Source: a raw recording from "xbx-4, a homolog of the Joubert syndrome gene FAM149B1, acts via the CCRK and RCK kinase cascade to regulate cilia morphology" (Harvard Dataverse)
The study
The authors study XBX-4, the worm homolog of the Joubert syndrome protein FAM149B1, in sensory cilia. They filmed GFP-tagged XBX-4 in amphid, phasmid and AWA cilia of wild-type and dyf-18 mutant worms, to make kymographs and measure particle velocities. DYF-18 is the worm CCRK kinase.

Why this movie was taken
It is one of the dyf-18 mutant AWA recordings. AWA is an olfactory neuron with cilia in the head. Grey is XBX-4::GFP, expressed from a gpa-4-derived AWA promoter (promoter and tag order inferred from the file name); dendrites and autofluorescence may also appear. Live head, single plane, one channel (488 nm), 212 frames about 0.301 s apart, 0 to 63.5 s; full field 512 x 512 px, 0.133 µm per pixel (about 68 µm across). No stimulus is recorded; age, immobilisation and orientation are unknown. Light smoothing, fixed contrast with gamma 0.64 (brightest spots may clip), no bleach correction. The stack was probably motion-aligned, so shifting black edges, jumps or rotations can be artefacts. The deposit includes recordings filed as not moving or discarded; which kind this is is not stated.

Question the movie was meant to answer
Where is XBX-4::GFP in AWA cilia without DYF-18, and do any particles move along them, and if so in which direction and how fast?

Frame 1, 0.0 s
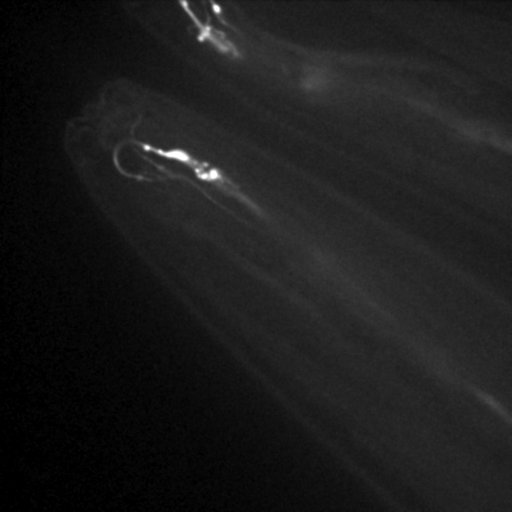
The AWA olfactory neuron sends a dendrite to the nose, where it ends in a cilium that normally branches into fine filaments enclosed by processes of the amphid sheath glia [PMC3965213] and carries odorant receptors. Intraflagellar transport (IFT) builds and supplies it: kinesin-2 motors haul trains of cargo from the base toward the tips, and dynein brings them back. The kinase DYF-18 (CCRK) activates the MAK-like kinase DYF-5; in other work, losing either lengthens cilia, and in AWA this pathway also promotes branching [PMC9391949]. This recording asks where XBX-4 goes, and whether it still travels, without DYF-18.

In this head, XBX-4::GFP is concentrated in a lumpy stretch about 10 µm long, comprising a rear cluster of blobs, an elongated swelling and small beads toward the nose. The faint process trailing back is probably the dendrite, so the rear cluster may mark the ciliary base region, though no base marker confirms this. Only a little XBX-4 reaches the thin filaments beyond. One curls back near the nose tip, and another fine process runs rearward, consistent with overgrown, sparsely branched cilia. The pile-up could reflect stalled cargo or simply swollen membrane. A second head lies alongside. One frame cannot show transport.

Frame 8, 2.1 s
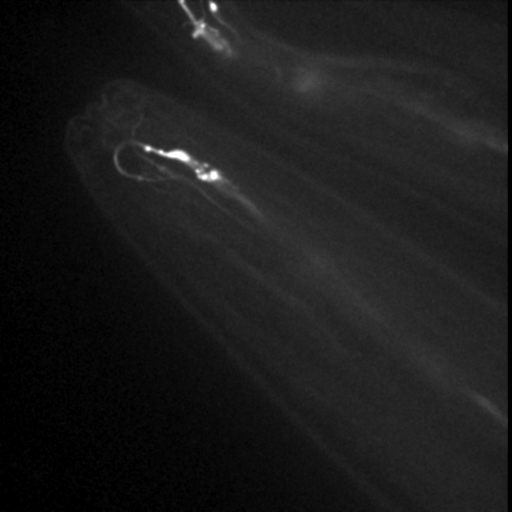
XBX-4 is already travelling in the curled filament while most of it stays put. A brighter stretch at the front of the loop moves away from the bead, from about 6.3 to 7.3 µm beyond it, at roughly 0.5 µm/s. If the rear cluster is the base, this is outward, anterograde traffic, probably XBX-4 riding a kinesin-2-driven IFT train, although no IFT marker is present. The speed lies near the slow end of worm IFT; in phasmid-type chemosensory cilia, kinesin-II also starts slowly, rising to about 0.35 µm/s across the transition zone and then speeding up [PMC11043347].

The front bead, elongated swelling and rear blobs keep their spacing, as do the small swellings on both filaments. These accumulations are therefore not riding trains; they could be tethered or stalled protein, or membrane swellings filled with XBX-4. Clipping in the brightest parts could hide exchange.

The curled filament, which seemed to fade out earlier, can now be followed until it meets the rearward process. The two may be one overlong cilium that turns back near the nose, although they could simply cross. A slight focus change explains this better than growth, which would be far too slow. The neighbouring head shifts by just under 1 µm, as a separate animal would.

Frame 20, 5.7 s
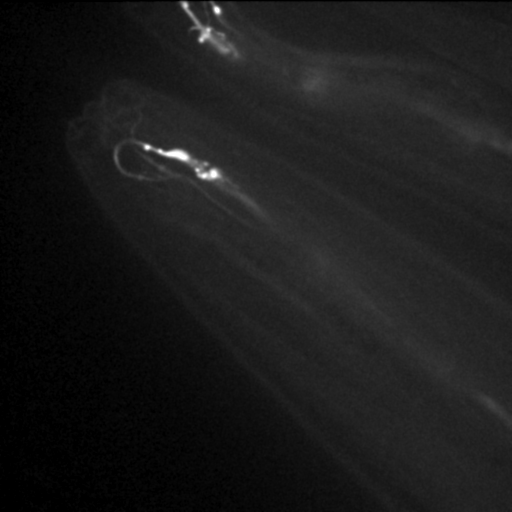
XBX-4 keeps moving outward along the curled filament. The brighter stretch rounds the front of the loop and runs down its returning arm, from about 7.3 to 9.2 µm beyond the front bead, still at about 0.5 µm/s. A steady speed along a bend is what a motor-driven train would give; diffusion would spread the signal instead, and head movement would carry the whole filament together.

The accumulations do not join in. The front bead, elongated swelling and rear blobs keep their order and spacing, as do the faint swelling on the curled filament and the one on the straighter filament beside it; their displacement of about 0.2 µm or less is largely shared, so the head or its alignment moved. Two pools of XBX-4 therefore coexist: a stationary one, tethered or filling fixed swellings, and a smaller mobile one.

The straighter filament now looks roughly continuous with the rearward process where the curled filament joins, so the single looping cilium suggested earlier is only one possibility; two cilia or branches may run together or simply overlap. No traveller can be resolved in these two dimmer processes.

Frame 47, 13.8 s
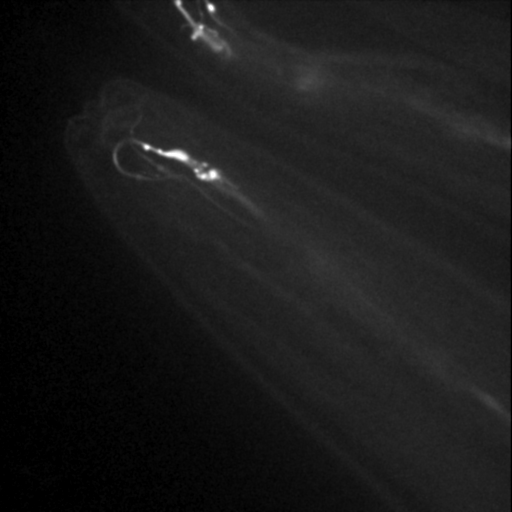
XBX-4 trains follow one another outward. The first reaches the returning arm of the curled filament near its faint swelling by about 7 s and is lost there, where it may unload, leave focus or become too dim. Behind it two more advance: one goes from about 3.6 to 6.1 µm beyond the front bead, rounding the front of the loop, the other from about 1.8 to 3.8 µm, past the crest. Both travel at about 0.3-0.4 µm/s. A dimmer patch also appears to move from the small second bead toward the front bead between about 9 and 13 s, so traffic probably starts upstream of the front bead. Nothing is seen returning.

The front bead, elongated swelling, rear blobs and filament swellings meanwhile hold their order and nearly their spacing. The elongated swelling and rear blobs lose some brightness, as the neighbouring head and surrounding tissue do, so bleaching is the simplest reason, and clipping still hides part of it. Most XBX-4 is thus retained while a small fraction is exported.

A short, wavy process running from the loop toward the nose is now sharper near its base, with a tiny spot there. It may be a branch near the loop's crest, or another filament crossing it.

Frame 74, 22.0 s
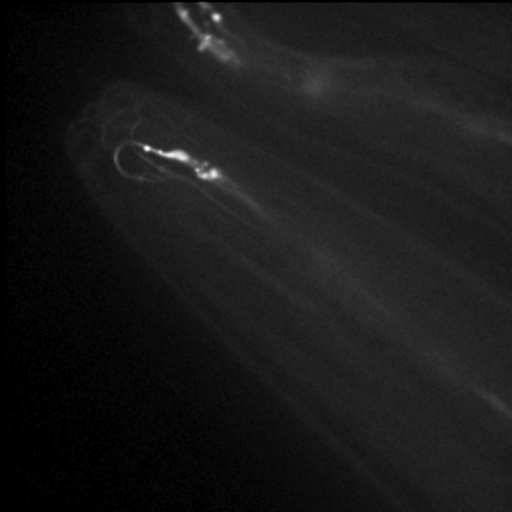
XBX-4 continues to leave along the curled filament. A new train emerges from the front bead at about 14 s and moves nearly 1.5 µm toward the loop's crest in 3 s, soon after the dim patch approached the bead from behind, so some cargo probably passes through the bead instead of stopping there. The two earlier trains advance as well, one down the returning arm to about 9 µm beyond the bead and the other round the front of the loop. All move at about 0.4 µm/s, and none comes back.

The stationary accumulations keep essentially the same spacing, and the faint swellings on the filaments shift by no more than about 0.3 µm. The whole pool tilts by roughly 2°, as expected from head movement or alignment. The neighbouring head jumps separately late in the interval.

The elongated swelling and rear blobs dim further, while the front bead holds up better. The neighbouring head dims too, so bleaching plus refocusing explains most of this; the few trains seen carry far too little to empty the pool.

The straighter filament now runs smoothly into the rearward process, while the curled one fades near their junction. This favours the straighter filament as the source of that process and weakens the single-loop idea.

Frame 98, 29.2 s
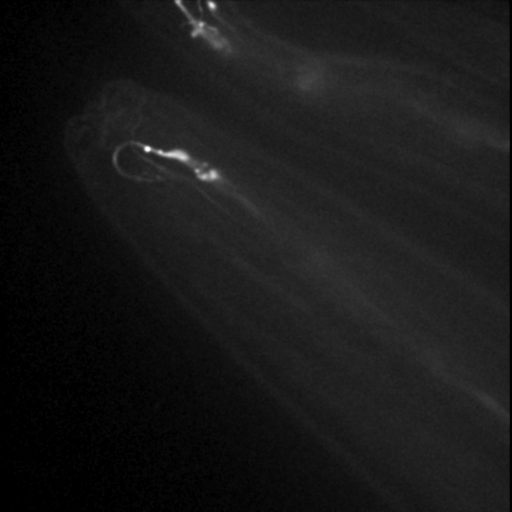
XBX-4 still travels outward round the loop. Another train moves from the front of the curled filament down its returning arm, from about 4.6 to 8.3 µm beyond the front bead, at roughly 0.6 µm/s, the fastest so far. No return traffic is visible, so XBX-4 may come back in pieces too small or dim to follow.

The front bead and rear blobs each shift by only about 0.2 µm, and the swellings on both filaments stay near their earlier sites. The neighbouring head jerks back and forth by over a micrometre, independently of this one.

The rear blobs and elongated swelling dim further while the front bead brightens slightly. Bleaching plus a slight tilt through the focal plane could do this, since the rear cluster also blurs. Cargo pausing in the bead on its way outward is another possibility now that trains are seen leaving it.

A small spot has become distinct near the rear end of the curled filament. It cannot be traced to an arriving train, which is lost several micrometres short of it, so a focus change revealing a local XBX-4 patch is likelier than delivery.

The rearward process has faded just behind the filaments' junction, so its continuity with the straighter filament is less certain than I suggested at 22.0 s.

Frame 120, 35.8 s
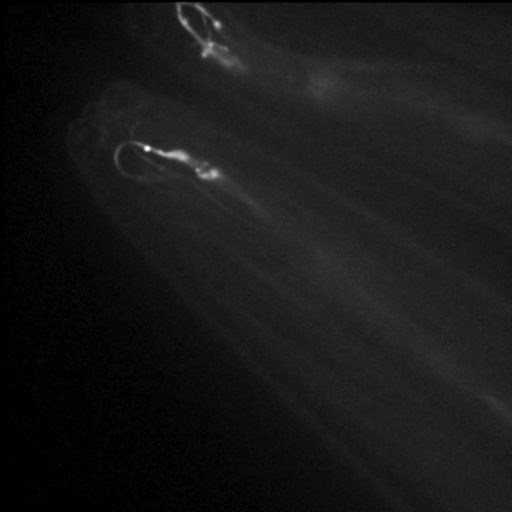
XBX-4 gathers at the front bead and then a strong train leaves it. The bead's rim is at its brightest near 30 s, and from about 33-34 s a compact bright stretch separates from its noseward side, reaching about 1 µm along the curled filament by 35.8 s. The order suggests cargo pausing or assembling in the bead before release, although a brief tilt at the same time makes the first half of that reading uncertain.

The rest of the pool stays where it was; the elongated swelling and rear blobs shift by no more than about 0.3 µm, and the swelling on the straighter filament keeps its place. The small spot near the rear end of the curled filament has faded into a diffuse patch. The little bead behind the front one and the fine filaments soften too, so a local patch slipping out of focus is likelier there than departure on a train.

The neighbouring animal slides about 3 µm, mostly between 33.7 and 35 s, bringing more of its cilia into view. These appear to arch into a loop carrying bright swellings. Looping and beading may therefore not be peculiar to one animal, as expected if they stem from losing DYF-18, although without a wild-type animal here that remains a guess.

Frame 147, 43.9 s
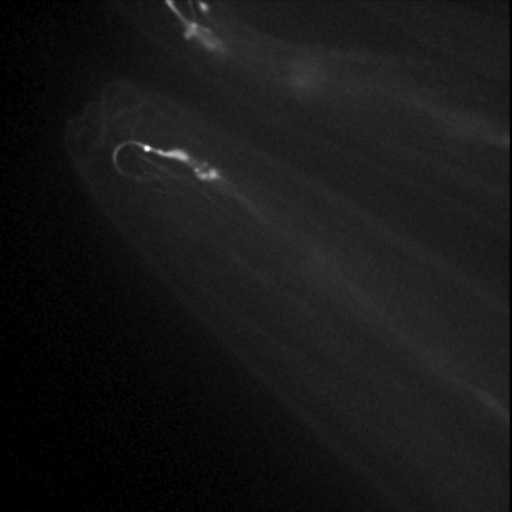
XBX-4 on the strong train is carried over the crest of the loop and toward its front, from about 1.0 to 4.1 µm beyond the front bead in 8 s, or 0.4 µm/s. The brightening of the loop's front therefore includes delivered cargo, not focus alone. The train keeps together along the bend, as an IFT train would, and no comparable patch moves the other way.

The front bead stays in place, the elongated swelling and rear blobs shift by only about 0.2 µm, and even the small bead behind the front one keeps its position. These remain tethered protein or fixed swellings beside the moving traffic.

The curled filament's returning arm fades into faint patches, and the swelling on the straighter filament, the wavy noseward process and the rearward process also weaken. The lips at the nose sharpen meanwhile, so the focal plane has probably moved relative to the head, with bleaching adding to the loss. This argues against reading these weaker patches as a cilium retracting.

The neighbouring animal slides about 2 µm farther by 37.6 s, showing more of its looped cilium, then reverses by over 4 µm within about 2 s and takes much of it out of view, while this head holds nearly still.

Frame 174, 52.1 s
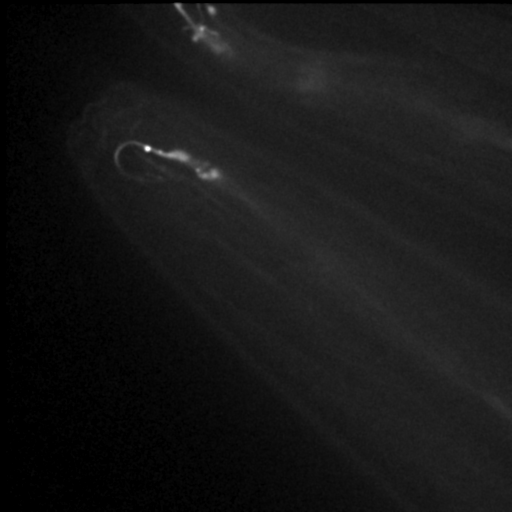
XBX-4 continues outward in two successive trains. The strong one passes the front of the loop and goes down its returning arm, from about 4.1 to 7.7 µm beyond the front bead, at roughly 0.4 µm/s, dimming as it goes. It has now been followed for more than 17 s along one filament, so that filament must offer a continuous track round its bend. A second train appears beyond the crest near 50 s and reaches about 3.4 µm. Dimming on the returning arm could mean cargo being shed, bleaching or the arm dipping out of focus.

The front bead, the small bead behind it, the elongated swelling and the rear blobs each shift by only about 0.1-0.2 µm, much of it shared, and keep their order. Such stability over 52 s fits tethered protein or XBX-4 filling fixed swellings, with only a minor mobile fraction.

The rear blobs soften while the front bead stays bright. On the curled filament's returning arm, faint stationary patches are slightly clearer near their earlier sites, and the wavy noseward process is faintly traceable again. These patches fade and reappear in place, so they are local and focus-dependent, unlike the trains.

The neighbouring animal shifts back and forth by roughly a micrometre, without a matching change in these cilia.

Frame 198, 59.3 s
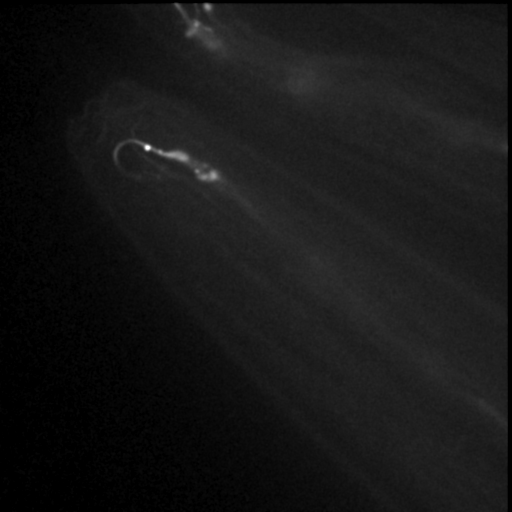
XBX-4 traffic stays outward. The train that appeared near 50 s rounds the front of the loop, moving from about 3.4 to 6 µm beyond the front bead by 58 s, at about 0.4 µm/s. Another, dimmer, leaves the bead at about 53 s and passes the crest. The strong earlier train is lost on the returning arm at about 8 µm. Trains thus still enter the filament every several seconds, although the pool behind them has dimmed by more than half, largely through bleaching.

The front bead, the small bead behind it and the elongated swelling stay nearly fixed, within about 0.15 µm. The rear blobs shift by about 0.2 µm while the front bead moves slightly the opposite way, a tilt of about 2° by the head or the alignment, not transport.

The rear cluster still shows bright lobes around darker gaps, as it has since the start. XBX-4 may line or sit between membrane folds or vesicles in a swollen compartment, though separate clumps would look similar. The wavy noseward process is clearer at its base, while the curled filament's returning arm fades; refocusing would explain both.

The neighbouring animal swings over more than 2 µm and ends about 1 µm from where it was.

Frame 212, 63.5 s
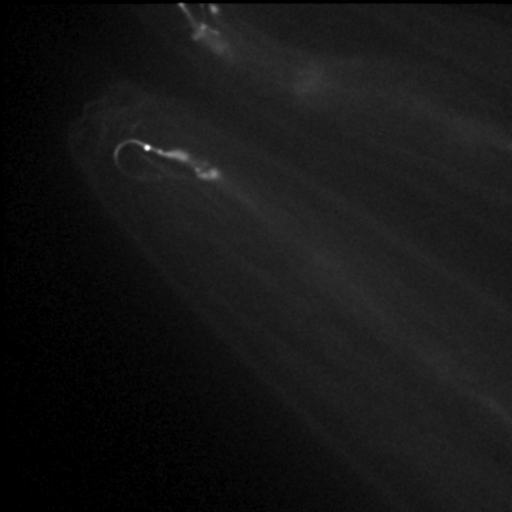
XBX-4 is still moving outward as the recording ends. The dim train that left the bead at about 53 s creeps on to nearly 4 µm along the curled filament, at about 0.3 µm/s. On the wavy process, the brightest patch shifts from about 1.3 to 2.2 µm beyond the loop after 60.8 s, possibly cargo heading toward the nose in a side branch, although this process is too faint to exclude a focus change.

The front bead, the small bead behind it and the elongated swelling barely move. The rear blobs shift by about 0.2 µm, largely undoing their earlier displacement, as a head or alignment rocking back would produce. They also blur, with the gaps between their lobes filling in, so the cluster has probably moved farther out of focus. The curled filament's returning arm fades too, with no particle seen coming back.

Across 63 s, most XBX-4 remains in this presumed base-and-proximal region, while a smaller fraction travels outward in at least eight followed trains at about 0.3-0.6 µm/s. Outward loading onto IFT therefore persists without DYF-18. Return traffic was not detected, but dim trains may be missed, and without wild type here neither the speed nor the pile-up can be blamed on DYF-18 loss.

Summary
AWA's cilium is built and supplied by IFT, with kinesin-2 carrying cargo outward and dynein returning it. In other work, loss of DYF-18 or DYF-5 lengthens cilia, and in AWA this pathway also promotes branching [PMC9391949]. In this dyf-18 mutant, XBX-4::GFP formed two pools. Most occupied a lumpy stretch about 10 µm long: rear blobs, an elongated swelling and small beads, probably the ciliary base and proximal cilium. These kept their order and nearly their positions for 63.5 s; their small shifts fit head tilt or alignment. A smaller fraction travelled outward along the filament that curls back near the nose. Trains were already moving at 0-7 s and kept coming; the clearest left the front bead at about 33-34 s and rounded the loop until about 53 s. The rear blobs and elongated swelling dimmed throughout, as the neighbouring animal did, so bleaching plus defocus explains most of the loss. The front bead stayed bright or brightened by 29.2 s. The neighbouring animal slid separately, notably near 34 s, and reversed between 37.6 and 39.7 s.

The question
This movie answers most of it. Without DYF-18, XBX-4::GFP lies mostly in the presumed base and proximal region, with weaker signal in the filaments. Particles do move: at least eight trains could be followed along the curled filament, all away from the front bead, which is anterograde if the rear cluster is the base. Their speeds were about 0.3-0.6 µm/s, averaging 0.43 µm/s. No return traffic was detected; backward particles about 10% above the filament's brightness should usually have been found, but weaker ones could be missed. The straighter and rearward processes were too dim to judge. A second dyf-18 recording in this dataset shows the same outward traffic at about 0.45-0.55 µm/s. The two wild-type recordings examined did not yield clear tracks in their stalks, so whether DYF-18 loss changes speed, direction or retention stays open.

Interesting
1. The front bead may be a waypoint. A dim patch approached it before a train left at about 14 s, and it was brightest near 30 s before the strong train left at 33-34 s. Cargo could pause or reassemble there. Confidence is low to moderate, because the bead's core is clipped and a tilt accompanied the brightening. Unclipped imaging with an IFT marker, and photobleaching the bead alone, would test it.

2. Trains follow the curled filament round its bend, so its track is continuous there despite the sharp turn. The neighbour and a second dyf-18 animal also have cilia that turn back, whereas a wild-type recording shows a short stalk ending in a fan of branches. An overlong cilium may buckle in limited space; the curl is clear, its cause a guess. A membrane marker, three-dimensional imaging and DYF-18 rescue would test it.

3. Only outward traffic was seen, and trains fade on the returning arm about 8-10 µm beyond the bead. XBX-4 might unload there and return by diffusion or on dim dynein trains, or the arm may simply leave focus. Confidence in a true lack of return is low. Brighter labelling and local photobleaching of the filament would show whether signal re-enters from the tip side.

